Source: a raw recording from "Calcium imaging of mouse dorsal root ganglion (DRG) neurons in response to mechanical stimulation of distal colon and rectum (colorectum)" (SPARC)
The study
The authors characterise how colorectal sensory neurons respond to mechanical and chemical stimuli and where they lie in thoracolumbar and lumbosacral DRGs. Colorectum, spinal nerves and DRGs are kept connected ex vivo in Krebs solution at 32–34°C.

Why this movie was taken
It is one of many recordings used to find neurons responding to colorectal stimuli. It shows the L6 DRG of a male mouse, 23.8 weeks, saline group. VGLUT2 sensory neurons express GCaMP6f (brighter when calcium rises); widefield. Only a small share of a ganglion's neurons serve the colon. The stimulus, read from the file name, is probably graded distension (15 to 60 mmHg steps); onset times are not recorded. Top: fluorescence as deposited, reduced in size. Bottom: same field, aligned, each spot's rise over its baseline relative to its surroundings (black none, white 5%), lightly smoothed in space and time. It hides field-wide changes; focus shifts, movement or debris can light it up, and rings or crescents are probably dust. 175 frames, about 35 s (timed from this mouse's other recordings); one frame in 12 kept, so brief events can be missed. Scale unknown.

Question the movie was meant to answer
Do any neurons in this ganglion change calcium during the recording, and if so where and when?

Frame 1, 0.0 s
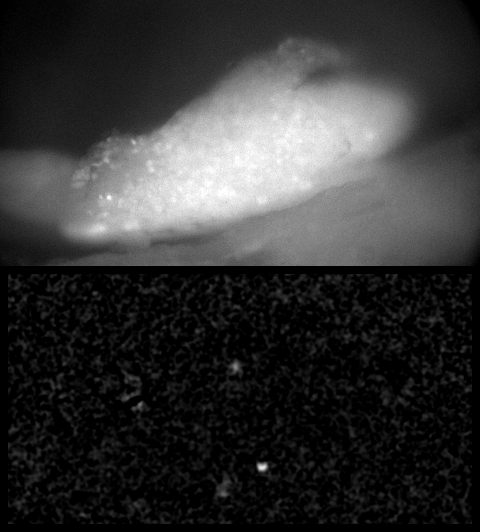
The L6 dorsal root ganglion houses the cell bodies of sensory neurons whose axons run through spinal nerves to peripheral targets and centrally to the spinal cord; a small minority supply the colorectum. Stretching the gut wall opens mechanically gated channels in their endings, and spikes travel to the ganglion, where they can invade the soma and open voltage-gated calcium channels. GCaMP6f in the VGLUT2 neurons reports that calcium entry, so the probable distension should pick out colonic afferents as scattered single somata, with buffering and pumps clearing calcium over roughly a second or more after firing stops.

At the start, the ganglion is mostly quiet. Many packed somata glow steadily, which reflects indicator content and resting calcium rather than firing, and most show no rise over baseline. The exception is a compact, soma-sized spot near the lower margin that coincides with a visible bright cell, probably a neuron already calcium-loaded, from spontaneous firing or an earlier stimulus; its slightly notched outline leaves an artefact possible. Two fainter, diffuse patches, one in the upper middle and one at the lower edge, could be deeper, blurred neurons. The irregular flecks among the bright cells at the upper left margin look more like slight tissue movement. With onset unknown, none can yet be tied to distension.

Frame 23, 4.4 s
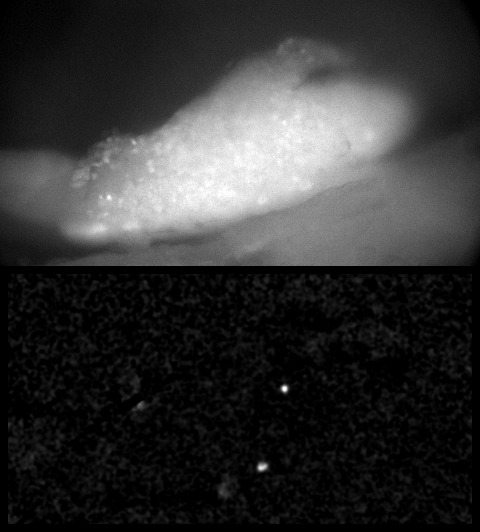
A single neuron in the middle of the ganglion has just taken on calcium, the first lasting onset in this recording. Its soma was at baseline until about 3.2 s, rose faintly by 3.6 s and is strongly lit by 4.4 s, at a spot where a small bright cell sits in the fluorescence image. A compact rise confined to one soma, with its neighbours dark, fits a spike burst invading that cell and opening its voltage-gated calcium channels, rather than movement or a focus shift. It could be a colonic afferent recruited by distension, but spontaneous firing is equally possible without an onset time.

A smaller event came before it: a compact soma inside the upper left margin lit up within the first 0.4 s and faded over the next 1–2 s, as a few spikes followed by clearance would do.

The neuron near the lower margin sagged by about a fifth until 2.4 s and is now back at its starting level. That weakens the idea of residual calcium from an earlier stimulus, or of a fixed artefact, and favours continued firing at a changing rate. The diffuse upper-middle patch fades away, perhaps a deep neuron clearing calcium, while the lower-edge patch persists.

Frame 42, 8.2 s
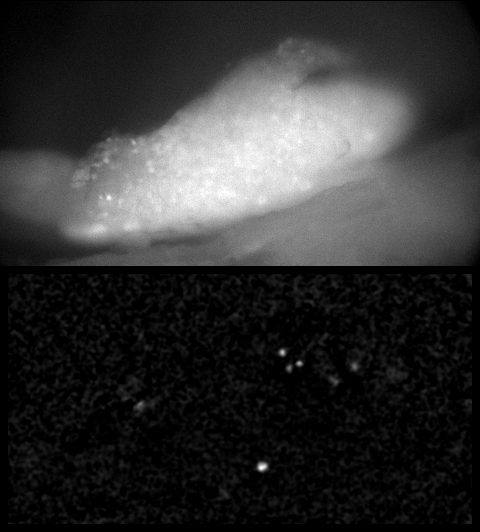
A group of neurons has begun to load calcium almost together, the first sign of a shared drive in this ganglion. Two small somata in the upper part, near the fold, rise from about 7.4 s, and a third close by joins by 8.2 s. Two blurrier spots farther right brighten over the same period, perhaps deeper cells. Several afferents being recruited within about a second fits a distension step crossing their thresholds, with small differences in threshold or firing rate staggering the onsets. The ganglion also jumps at about 8.2 s, but by less than a tenth of a soma's width and after the first two cells had risen, so movement cannot explain these compact spots. The stimulus time is unknown.

The central neuron had already cleared its calcium: it stayed high to about 5.6 s, then fell to near baseline by 7.2 s, losing half in under a second, as expected when firing stops and pumps and buffers take over. Its silence during the group's onset suggests an earlier, separate burst, possibly spontaneous. The lower-margin neuron still shows no real decay, so sustained firing remains the better reading. The lower-edge patch has nearly faded.

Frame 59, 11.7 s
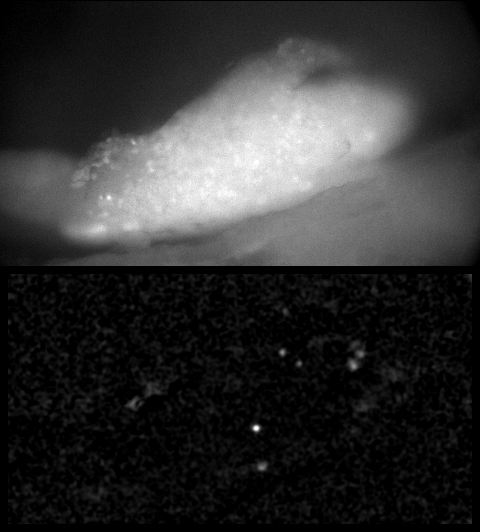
The neuron near the lower margin is finally clearing its calcium. It holds until about 10 s, then dims to under half its level by 11.7 s, and its soma fades in the fluorescence image too. This argues against the fixed artefact I kept open and favours a real neuron whose long firing has slowed or stopped.

As it falls, a second mid-ganglion neuron loads calcium: absent at 9.9 s, faint at 10.3 s, strong by 11.7 s. It is not the cell that fired near 4 s; it lies about seven soma widths away, toward the lower margin, and the earlier cell stays dark throughout. Its neighbours stay dark as well, so this is a burst in one newly active cell, whether spontaneous or evoked.

The upper group does not act as one unit. Its third member, the lowest, is gone by 9.3 s, the upper neuron peaks near 8.7 s and the right-hand one near 9.9–10.5 s before both fall. Differing thresholds, firing rates and adaptation to one stimulus could produce this staggering, as could separate bursts. The blurred cluster to their right strengthens and persists, perhaps deeper neurons or tissue shift.

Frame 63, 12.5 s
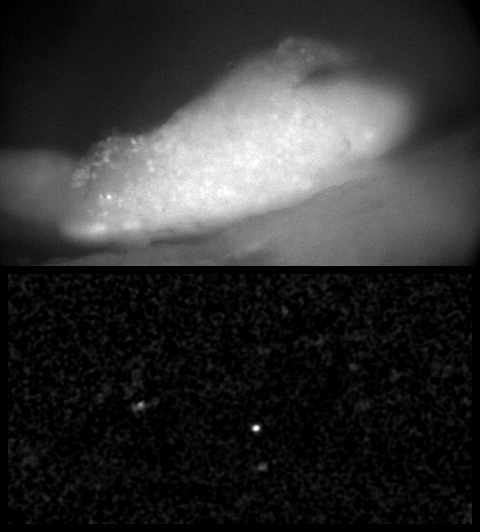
The ganglion's activity is narrowing to one neuron, as the upper group clears its calcium while the second mid-ganglion cell stays loaded. The two small upper neurons, already falling, dim steadily and reach baseline by about 12.5 s. This fits firing having stopped, with pumps and buffers removing the remainder. Their whole bout lasted about 5 s, and it ends as the ganglion springs back by less than a tenth of a soma at 12.1 s. In this group's earlier work distension came as four steps of 5 s each (PMC6513768), so the two changes could mark the release of one pressure step, though one bout is not proof.

The second mid-ganglion neuron holds its signal throughout, now about two seconds after its rise began, so it is probably still firing. The display's upper limit could hide a slow decline, however. The lower-margin neuron keeps fading slowly, to about a third, perhaps because a low firing rate or slow extrusion delays full recovery.

The blurred cluster I described as persisting is almost gone by 12.5 s. It vanishes with that small spring-back, as an elongated band along the upper-left ganglion edge flares and breaks up. Movement therefore becomes a stronger explanation for the cluster, though deep neurons clearing calcium remain possible. No new neuron is recruited.

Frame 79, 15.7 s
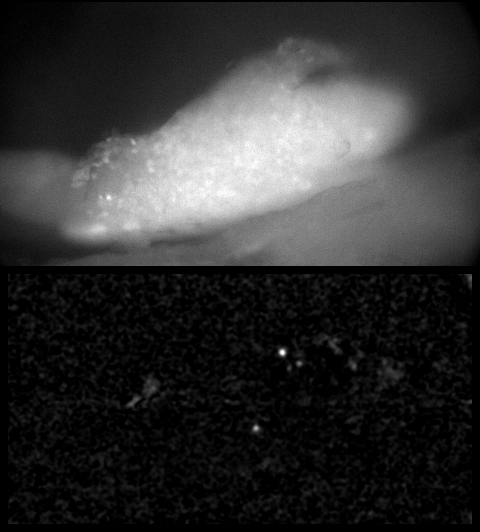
The neurons near the fold are loading calcium again while the second mid-ganglion cell lets go. The upper soma there is at baseline at 13.9 s, rising by 14.1–14.3 s and strong by 14.9 s, with the two others fainter beside it. They lie exactly where the earlier group was, so the same three cells are in a second bout, starting about 6.6 s after the first. The ganglion is displaced slightly again just as they rise, by much less than a soma's width, which fits a repeated mechanical stimulus such as a second distension step, though two bouts cannot establish a rhythm.

The second mid-ganglion neuron stays high until about 14.9 s, then falls to roughly 60% by 15.7 s, suggesting its long burst has slowed or ended. Its course ignores the fold cells' timing. The lower-margin neuron has almost completed its recovery, near baseline by about 15 s.

The blurred patches farther right return with the upper group, and the left-edge band changes shape by 15.7 s. Tissue movement accompanying distension could therefore explain those diffuse signals, while the compact somata favour real firing.

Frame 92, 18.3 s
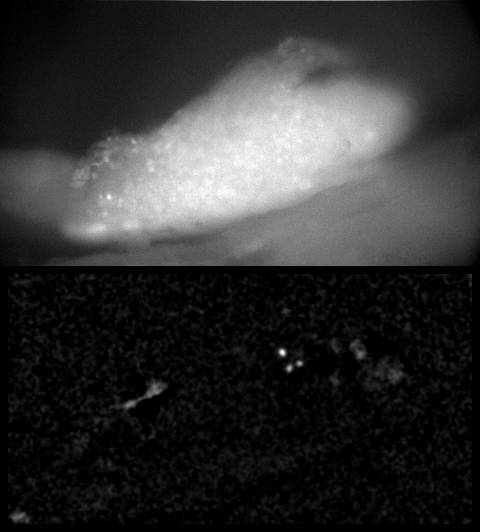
Three neurons near the fold are now calcium-loaded together, so the second bout there is stronger than the first. The leading, upper soma stays strongly lit throughout, about 4 s after its onset. The two beside it, faint at 15.7 s, climb in turn: the right-hand one is clearly brighter by 16.9 s and the lower one builds from 17.3 to 18.3 s. Sustained firing with stepwise recruitment fits afferents of differing threshold or firing rate responding to a maintained stimulus such as distension, although coincident spontaneous bursting remains possible.

The second mid-ganglion neuron clears its calcium, fading smoothly from about 60% to a small remnant by roughly 17.9 s. That slow tail suggests firing has ended and extrusion dominates. Its fall while the fold cells climb argues against one drive common to all responsive cells.

The left-edge band sharpens abruptly at 16.9 s with a dark flank, the mark of a tissue shift. The shift is under a tenth of a soma's width, too small to create the rises at the fold, and the lower fold neuron keeps rising after it; the blurred patches farther right remain ambiguous.

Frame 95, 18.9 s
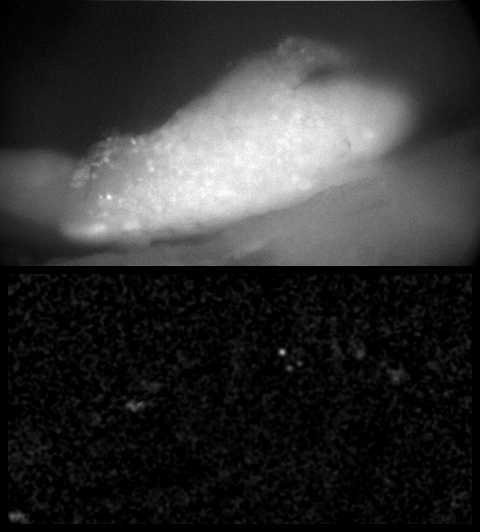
The three neurons near the fold begin to clear calcium together, the end of a second bout that lasted about 5 s, like the first. They hold until about 18.5 s; by 18.9 s the leading soma has lost about a quarter of its signal and remains the brightest, while its two neighbours have lost more than half and become faint. If spiking stopped in all three at once, pumps and buffers would lower their calcium at this pace: the neuron that fired near 4 s also halved in under a second, and the second mid-ganglion neuron was simply slower.

Over the same moments, the ganglion springs back between 18.5 and 18.7 s, the left-edge band loses its dark flank and breaks up, and the blurred patches farther right fade. The displacement is about a tenth of a soma's width, which can light an edge but is too small to erase compact somata. A simultaneous stop in firing and release of the tissue is what the end of a pressure step would look like, and the first bout ended with the same spring-back. No stimulus record confirms it. No new neuron is recruited.

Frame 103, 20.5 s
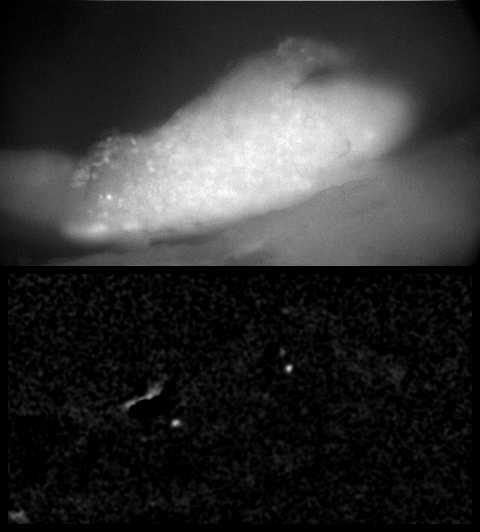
A neuron inside the ganglion, close to the left-edge band, is loading calcium as the fold neurons restart in a different order. The fold group first finishes clearing: its leading soma is down to a faint remnant and the others dark by 19.9 s. The edge-side soma appears faintly at 19.7–19.9 s and climbs to a compact, bright spot by 20.5 s. It lies where a soma flashed briefly in the first half second, so it is probably the same cell firing again, more strongly.

The edge band reforms with its dark flank by 20.3 s, but the ganglion moves only a few hundredths of a soma's width at this point. The edge-side soma also began rising earlier, so firing explains it better than displacement. At the fold, the former lower follower reappears at 20.3 s and is strong by 20.5 s, while the old leader stays faint. The third bout thus starts about 6 s after the second but with a different leader, and with little return of the blurred patches farther right. A recurring stimulus such as a stepped distension would give the timing; the changed order suggests that each afferent has its own threshold and adaptation, or that some bursts are independent.

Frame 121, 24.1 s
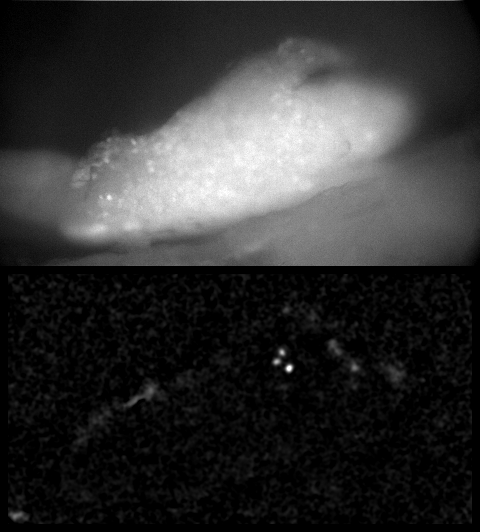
The fold is in a third bout, with a changed membership and each neuron loading calcium on its own schedule. The lower cell that restarted first is already bright at 20.5 s and the upper one climbs to strong by 21.5–21.7 s. A neuron not seen in the earlier bouts, just left of them, is absent until 21.9 s, then strong by 22.5–22.9 s. The right-hand cell, a full member of the first two bouts, gives only a faint, brief signal around 22 s. The three bright cells stay loaded to 23.5 s; by 24.1 s two dim while the lower one is at its brightest. Opposite changes in adjacent somata, while the ganglion is almost still, favour separate spike trains.

The edge-side soma clears its calcium smoothly, about half by 21.7 s and down to a fifth by 22.9 s, while the edge band persists, which supports a real burst that has ended.

Bouts at the fold now start near 7.4, 14.1 and 20.2 s, and the first two lasted about 5 s with quiet gaps between. That spacing fits a train of 5 s pressure steps like those used by this group (PMC6513768), with more cells joining as pressure climbs. Gut contraction is a weaker candidate if the bath contained nifedipine, as in that work. The steps themselves are not recorded, so this remains a strong inference.

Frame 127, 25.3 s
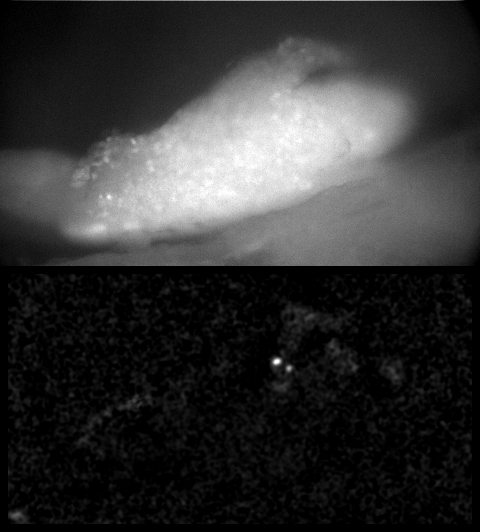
The three neurons near the fold are separating, with one reloading calcium as its neighbours let go. The upper soma clears steadily from 24.1 s and is essentially dark by 25.1 s, as expected if its firing has stopped and pumps and buffers take over. The left member of the trio, which had dimmed by 23.9 s, recovers from 24.3 s and is the brightest by 25.3 s, so its dip was probably a lull in firing rather than the end of its bout. The lower neuron stays strong until about 24.9 s, then drops to roughly 60% by 25.3 s.

The left-edge band breaks up and the patches farther right fade at the same time, while a haze grows around the fold, because the ganglion shifts back slightly at about 25.1 s, as it did when the first two bouts ended. The shift is only a few hundredths of a soma's width, so the lower neuron's drop is mainly real clearance. This bout, too, seems to be ending about 5 s after it began, which fits release of a third pressure step, although the left soma's late reloading shows that the cells do not simply copy one shared input. No new compact soma is recruited.

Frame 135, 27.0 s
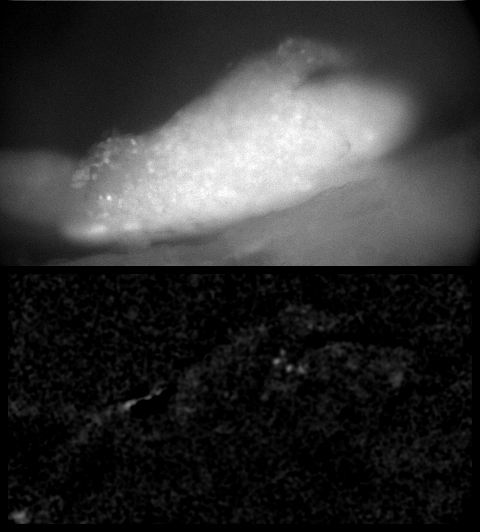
The fold neurons finish their third bout, then faint signals return in several of them at once, perhaps the start of a fourth. The lower neuron, already falling, drops to a faint remnant by about 25.9 s. The left one stays bright to 25.5 s, falls by 25.9 s and then holds roughly half its signal before easing further, which fits firing that has slowed rather than stopped. At 27.0 s the upper and lower somata reappear together, with another spot to their right. That spot lies about one soma's width below the right-hand cell of the first two bouts, so it is probably a neighbour not active before.

This restart is less secure than the staggered third bout. All three spots appear within about 0.4 s and are still faint, as the left-edge band sharpens and the ganglion shifts again at about 27.0 s. Still, the shift is a twentieth of a soma's width or less, and the timing, about 6.6 s after the last restart, continues the earlier spacing. A fourth and last step of a graded distension would be expected to begin here. Continued, independent rises would favour firing.

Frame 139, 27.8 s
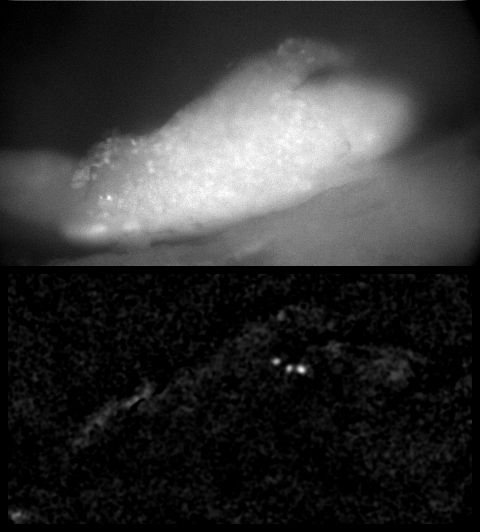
The fold neurons are now in a genuine fourth bout, with calcium still building in three of them. The lower soma strengthens to a bright, compact spot by 27.4 s. The newly active neuron to its right climbs steadily from a faint blur to become the brightest by 27.8 s, so it is probably being driven into sustained firing. The left soma, still partly loaded from the third bout, rises again only at 27.8 s. The upper one fades into the background by about 27.6 s, so its brief return was at most a few spikes.

The ganglion stays in its slightly shifted position while these cells keep rising, and the left-edge band loses most of its dark flank by 27.4 s. Movement is therefore a poor explanation for compact somata that climb at different rates. A new neuron strongly recruited in the fourth bout fits a higher pressure crossing a higher threshold, as this group described for high-threshold muscular afferents (PMC6513768). With only one such cell and no pressure record, independent bursting remains possible.

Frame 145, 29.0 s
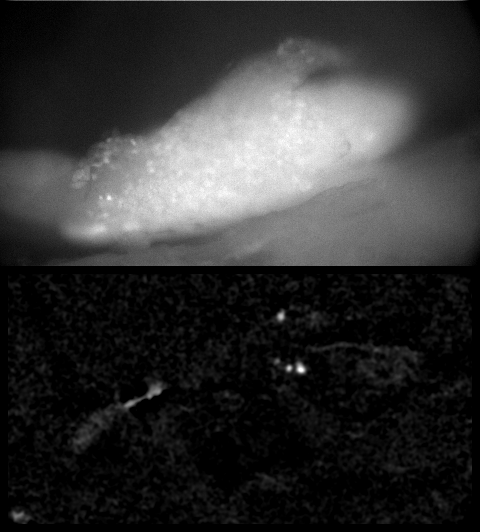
The fourth bout is splitting by cell, with one fold neuron clearing calcium while its two neighbours stay loaded. The left soma peaks at about 28.0–28.2 s, then declines smoothly to a faint remnant by 29.0 s, as expected if its firing has slowed or stopped. The lower one strengthens until about 28.4–28.6 s and then eases slightly, while the newly recruited right-hand neuron stays brightest, consistent with continued firing, although the display limit could hide changes in it.

A separate soma on the small lobe above the fold rises steadily from a faint blur at 27.8 s to a compact, bright spot by 28.6–29.0 s. It lies more than five soma widths from the upper fold cell, so it is another neuron, recruited for the first time. It sits near the tissue margin, where a small shift can change brightness, and the left-edge band and a thin line along the fold sharpen now. But the ganglion moved at least as far in the first two bouts without lighting this spot, so firing is the likelier cause. The opposite courses of these somata favour separate spike trains, which a graded stimulus acting on afferents with different thresholds could still drive.

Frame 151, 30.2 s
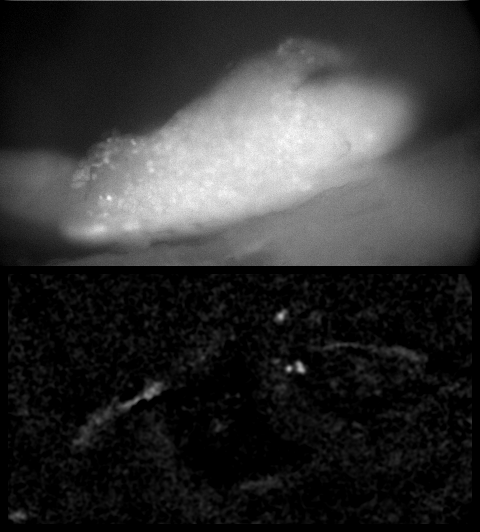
The fourth bout is winding down slowly, with the left fold neuron near baseline and its neighbours still loaded but starting to ease. The left soma's remnant disappears by about 29.6 s, completing the clearance that began near 28.2 s. The lower neuron brightens again around 29.6 s, probably from a few more spikes, then dims modestly by 30.2 s. The newly recruited neuron is strongest until about 29.4 s and then weakens gradually, as expected if firing slows and extrusion begins to outpace calcium entry. As it eases, a second soma emerges touching its upper side, peaking near 29.4 s: the right-hand cell of the first two bouts, firing again.

The left-edge band and the line along the fold persist throughout, and the ganglion holds its shifted position, so this gradual easing is clearance or adaptation during a maintained state rather than a release. The soma on the small lobe dips slightly and then recovers and holds, which fits sustained firing better than a displacement that does not change. A faint, irregular patch appears mid-ganglion from 29.6 s, but it is too weak and diffuse to count as a recruited neuron.

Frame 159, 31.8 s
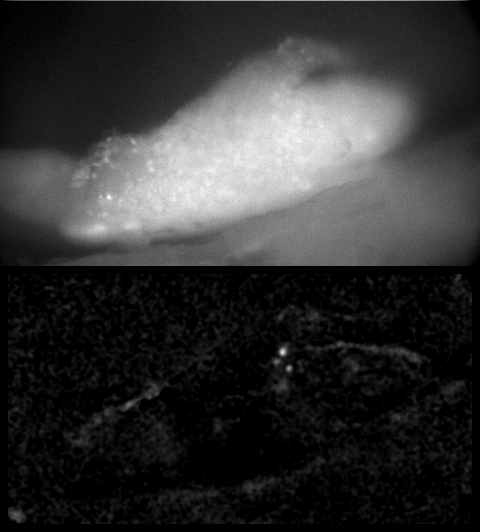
The upper fold neuron is loading calcium as its neighbours let go, so activity passes from cell to cell within the fourth bout. Its soma is barely visible at 30.4 s, compact and bright by 30.8 s and strongest around 31.0–31.4 s, then eases only slightly, which fits a fresh, sharp burst. The newly recruited neuron and the right-hand cell touching it clear over the same period, falling to background by about 31.6–32 s. The lower one holds until about 31.0 s and then dims to a moderate level, probably as its firing slows. A weak signal returns where the left soma lies, too faint to call a burst.

The lobe soma fades from about 31 s. The ganglion springs back at about 31.6 s and the left-edge band weakens, the same small return that closed the three earlier bouts, again roughly 5 s after the bout began. Most of the fall at the fold and lobe started before this return, so movement does not explain it. The upper cell's late onset is not a new bout of the group but one afferent firing late in the fourth, which shows how loosely individual spike trains follow any shared step.

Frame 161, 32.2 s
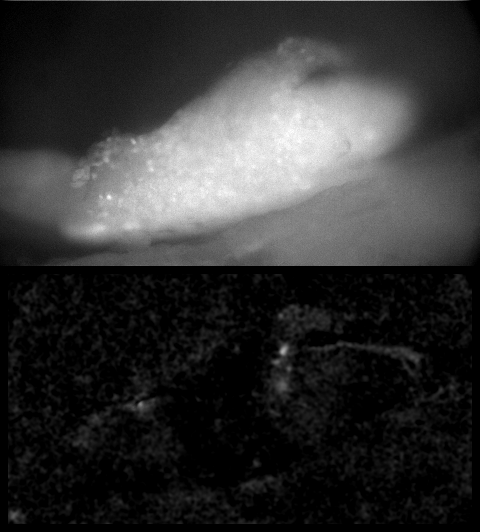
The fold neurons are clearing calcium after their latest bursts, and the ganglion's return shift is already over, so this fall mostly reflects reduced firing. The lower soma dims steadily from moderate to barely visible by 32.2 s, continuing a decline that began near 31.0 s, which fits spiking that has stopped while pumps and buffers remove the remainder. The upper soma stays the brightest but eases and looks elongated against a growing haze. The left soma keeps only its weak signal.

The left-edge band collapses by 32.2 s to a short bright patch with a dark flank, while a broad haze grows over the lobe and a blurred patch strengthens slightly below the trio, where the first central neuron fired near 4 s. The patch is about twice the width of that soma, so weak, out-of-focus activity there cannot be told from the haze. Changes this diffuse favour a focus or illumination change over recruitment. A faint spot near the lower margin appears only at 32.2 s, too briefly to call a burst.

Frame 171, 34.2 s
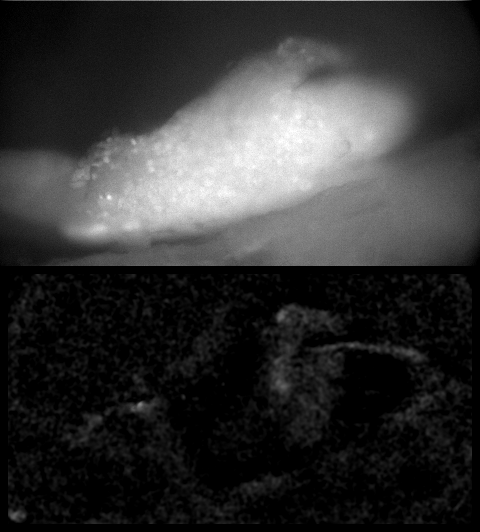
The fold neurons fall quiet near the end of the recording, after one last small handover. The upper soma clears from 32.2 s and is lost in the background by about 33.2 s. The left soma, only weakly lit before, brightens to a compact spot that peaks near 33.0 s, then fades to almost nothing by 33.8–34 s. Its rise as its immediate neighbour falls fits a short, separate spike burst, with pumps and buffers clearing the calcium within about a second. It comes after the fourth bout and the tissue's return, so it may be spontaneous or an after-discharge.

A diffuse haze spreads below the trio and over the lobe, while a sharply bounded dark area opens beneath the fold line. The ganglion is back at its starting position and still, so this broad, structureless change points to focus or illumination rather than displacement or recruitment, and it could hide weak residual signals. The patch below the trio grows with the haze, making a deep neuron less likely. The lobe's tip begins to brighten again by 34.2 s, too ambiguously to call firing. The faint lower-margin spot is gone by 32.6 s, so it was not a sustained response.

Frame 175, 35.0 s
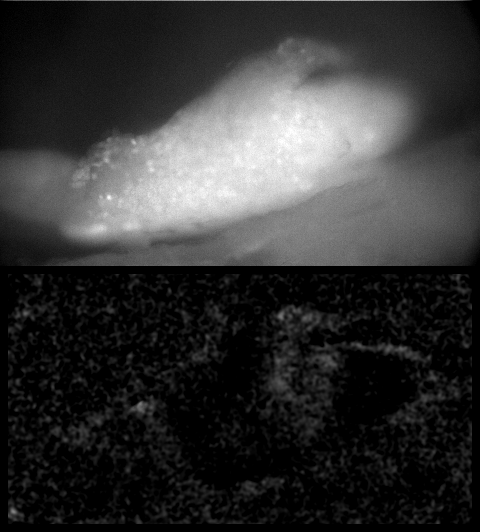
The ganglion stays largely quiet to the end of the recording, with no clear new calcium rise. Around the fold, the weak remnant beside the former trio fades into the haze by about 34.6 s, as expected if firing has stopped and pumps and buffers have removed most of the calcium. The haze and the dark area beneath the fold line persist although the ganglion has returned to its starting position, so focus or illumination has probably changed, and weak activity could be hidden there. The lobe's tip climbs modestly to 34.6 s and then eases, at the site of the soma that was active in the fourth bout; a weak second burst is possible, but the brightening haze around it leaves this open. The bright patch at the left edge barely changes. The grainier last frame is probably less smoothing, not activity.

Overall, about ten neurons did change calcium: two separate mid-ganglion cells, the lower-margin cell, the edge-side cell, five cells at the fold and probably one on the lobe. The fold cells fired in four bouts of about 5 s, some 6.5 s apart, each accompanied by a small shift of the ganglion. That timing fits four distension steps; the other cells kept their own time and may have been spontaneously active. Proof would need the stimulus record.

